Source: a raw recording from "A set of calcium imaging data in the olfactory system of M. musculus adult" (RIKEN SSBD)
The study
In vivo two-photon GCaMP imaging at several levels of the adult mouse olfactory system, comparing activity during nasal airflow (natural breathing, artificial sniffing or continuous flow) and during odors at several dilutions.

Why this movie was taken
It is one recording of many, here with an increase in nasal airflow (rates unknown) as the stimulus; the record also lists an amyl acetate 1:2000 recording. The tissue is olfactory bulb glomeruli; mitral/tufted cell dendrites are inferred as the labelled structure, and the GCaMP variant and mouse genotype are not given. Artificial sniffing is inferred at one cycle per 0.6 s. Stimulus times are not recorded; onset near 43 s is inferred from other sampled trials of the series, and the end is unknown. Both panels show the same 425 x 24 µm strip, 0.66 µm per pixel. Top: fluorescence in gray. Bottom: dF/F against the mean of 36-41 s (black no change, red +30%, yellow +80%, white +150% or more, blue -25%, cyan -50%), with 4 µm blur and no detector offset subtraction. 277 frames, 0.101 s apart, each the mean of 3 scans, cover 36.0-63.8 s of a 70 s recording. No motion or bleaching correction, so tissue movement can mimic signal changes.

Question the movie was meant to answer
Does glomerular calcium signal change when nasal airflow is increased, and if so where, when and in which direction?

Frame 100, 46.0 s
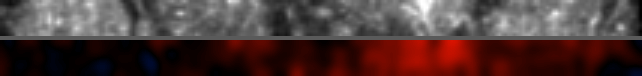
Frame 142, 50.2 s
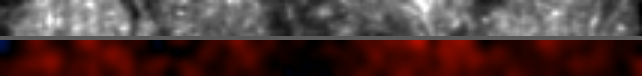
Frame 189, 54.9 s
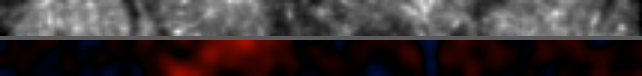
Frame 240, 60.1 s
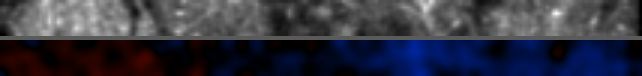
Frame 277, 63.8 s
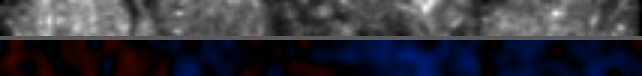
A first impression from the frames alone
The strongly driven glomerulus drops within about a second to a lasting level below rest. Seen: the sampled line near the process switches sharply near 58.1-58.2 s from positive or near-zero values to values below baseline that last to the end. At 62.2 and 63.0 s the deficit covers roughly the territory of the earlier rise, including dim neuropil away from the bright process, and the nearer border is fairly abrupt. The other glomeruli fall only a few percent. Inference: this could be loss of tonic sensory drive in adapted axons, lingering periglomerular inhibition, or a depressed state after strong activity. Extension into dim neuropil weakens a focus shift of the process alone as the cause, and confinement to one territory weakens uniform bleaching. My notes record a similar drift of about 8% in this glomerulus before odor in another recording, so a slow change of state unrelated to airflow stays open.

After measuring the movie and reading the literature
One glomerulus settles below its earlier resting level
In a mouse's smell centre, one input unit excited by stronger airflow later dropped within about a second to roughly 14% below its earlier level, but the same unit also declined by a similar amount before any smell arrived in another recording, so the drop cannot be credited to the airflow.

First, what could not be tested: there is no repeat of the airflow trial, no no-stimulus recording, no airflow trace and no calcium-insensitive label. The cause of the drop is therefore open.

The drop itself is real. In 1 of 1 airflow movies, glomerulus G3 rises by about 45% with airflow, returns to about +1% by 54-56 s, fires two late bursts, and falls from +14% to -21% between 57.8 and 58.8 s. It then stays near -14% for the remaining 5.5 s. A step fits better than a line, both halves of the strip agree, and dim and bright pixels lose the same fraction. Image shifts are negligible and simulated movement or blur does not reproduce it. An unchanged neighbour excludes bleaching.

Averaging three scans into 0.1-s frames cannot create a level lasting seconds, and the measurements use the gray panel, not the blurred colour panel. The excerpt matters more: 'below rest' depends on 36-41 s being rest, and recovery after 63.8 s is out of view. In the odor movie, moving the baseline from 36-41 to 41-43 s reduces later suppression to -0.5 to -5.5%.

The same glomerulus also declined without a stimulus in 1 of 1 other movie, from +7.5 to -8.3%, five seconds before the odor-linked rise. Thus a fall of this size does not require airflow. This is the refutation the first reader named for an airflow-linked cause, although one event cannot decide it.

Measurements against my reading: in the airflow movie 3 of 6 regions step down within 0.6 s (G3, G4 and the right edge), which suggests a shared cause there; in the odor movie a ramp fits almost as well as a step; no return upward was seen; the common floor between movies is approximate; and the step test gives small p values even for a 6% baseline change. The deficit is also deepest where the airflow rise was largest (r = -0.74), which favours an after-effect. Yet G2 and the gap, which rose as well, fell two seconds earlier and barely went below baseline.

I therefore hold a stimulus-independent change of basal activity at about 50%, an after-effect at 28%, and a shared flow or state change at 17%. The nearest known result that I opened is the slow alternation of active and quiet periods in rat mitral cells; glomerular basal activity is itself known but described as very stable. What remains new is one abrupt, territory-wide fall in one glomerulus. The probable source paper was not accessible and may plot this trial.

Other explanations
(1) After-effect of the airflow response (loss of tonic sensory drive, lingering inhibition, depression): ~28%. For: largest deficit where the rise was largest (r = -0.74); G4 and edge, which also rose, fall with it; after odor G4 and the edge undershoot by ~15% at 54.9 s. Against: G2 and the gap, which also rose, had fallen at 56.4 and 55.8 s, to only -3.6 and -2.2%; the odor undershoot recovers within ~5 s, this does not in 5.5 s; G3 declines without a stimulus in the other movie. (2) Shared change at ~58.2 s in airflow or brain state (including airflow ending there or set lower): ~17%. For: coincident falls in 3 of 6 regions. Against: G1 and G2 do not join; rhythm persists. Needs the airflow trace, which does not exist in the record. (3) Focus or motion, or vascular dimming: ~4%. Against: tiny shifts, proportional loss, contrast kept. Axial motion was tested only indirectly, and a calcium-insensitive label is absent. (4) Bleaching: <1%; G1 is at 0.0% at 62-63.9 s.

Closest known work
Nearest: PMC4254087 (opened, passages read): rat mitral cells alternate between active bursts and quiet periods of tens of seconds to minutes; one example of post-activation inhibition. Same: slow spontaneous changes of basal output with respiratory modulation. Differs: single-cell spikes, rats, neighbouring cells asynchronous; here calcium over a glomerular territory. What is left as new: the territory-wide fall of ~14% in about a second, seen once. PMC13116878 (opened, passages): glomerulus-specific basal calcium, partly airflow- and cholinergic-driven; called extremely stable, which speaks against spontaneous changes (awake mice, different indicator). PMC8059884 (opened, passages): suppressed M/T calcium usually goes with reduced glutamate. PMC3027679 (opened, passages): nasal airflow without odor changes M/T firing; no flow-step after-effect in passages read. PMC3166066 (opened, passages): nerve block left spontaneous MOB firing unchanged, against tonic sensory drive as main source. PMC11908152, PMC3610170 (opened, passages): M/T suppression; resting fluorescence depends on state. PMC3778317 (abstract only): basal forebrain stimulation changes M/T firing for 2-35 s.

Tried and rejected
Bleaching; lateral shift and blur, with simulated cases; duplicates and saturation; missing bursts alone; loss of sniff rhythm. Withdrawn from my first version: 'switch between two states' as established, since there were no returns and the odor decline fits a ramp almost as well; and confinement to one glomerulus, since G4 and the edge step down together with it. Also withdrawn as independent support: the low level throughout the odor movie. Against a 41-43 s baseline G3 is only -0.5 to -5.5% from 46 s on, so most of that apparent suppression comes from the baseline window. Source paper not found; search quota used up.

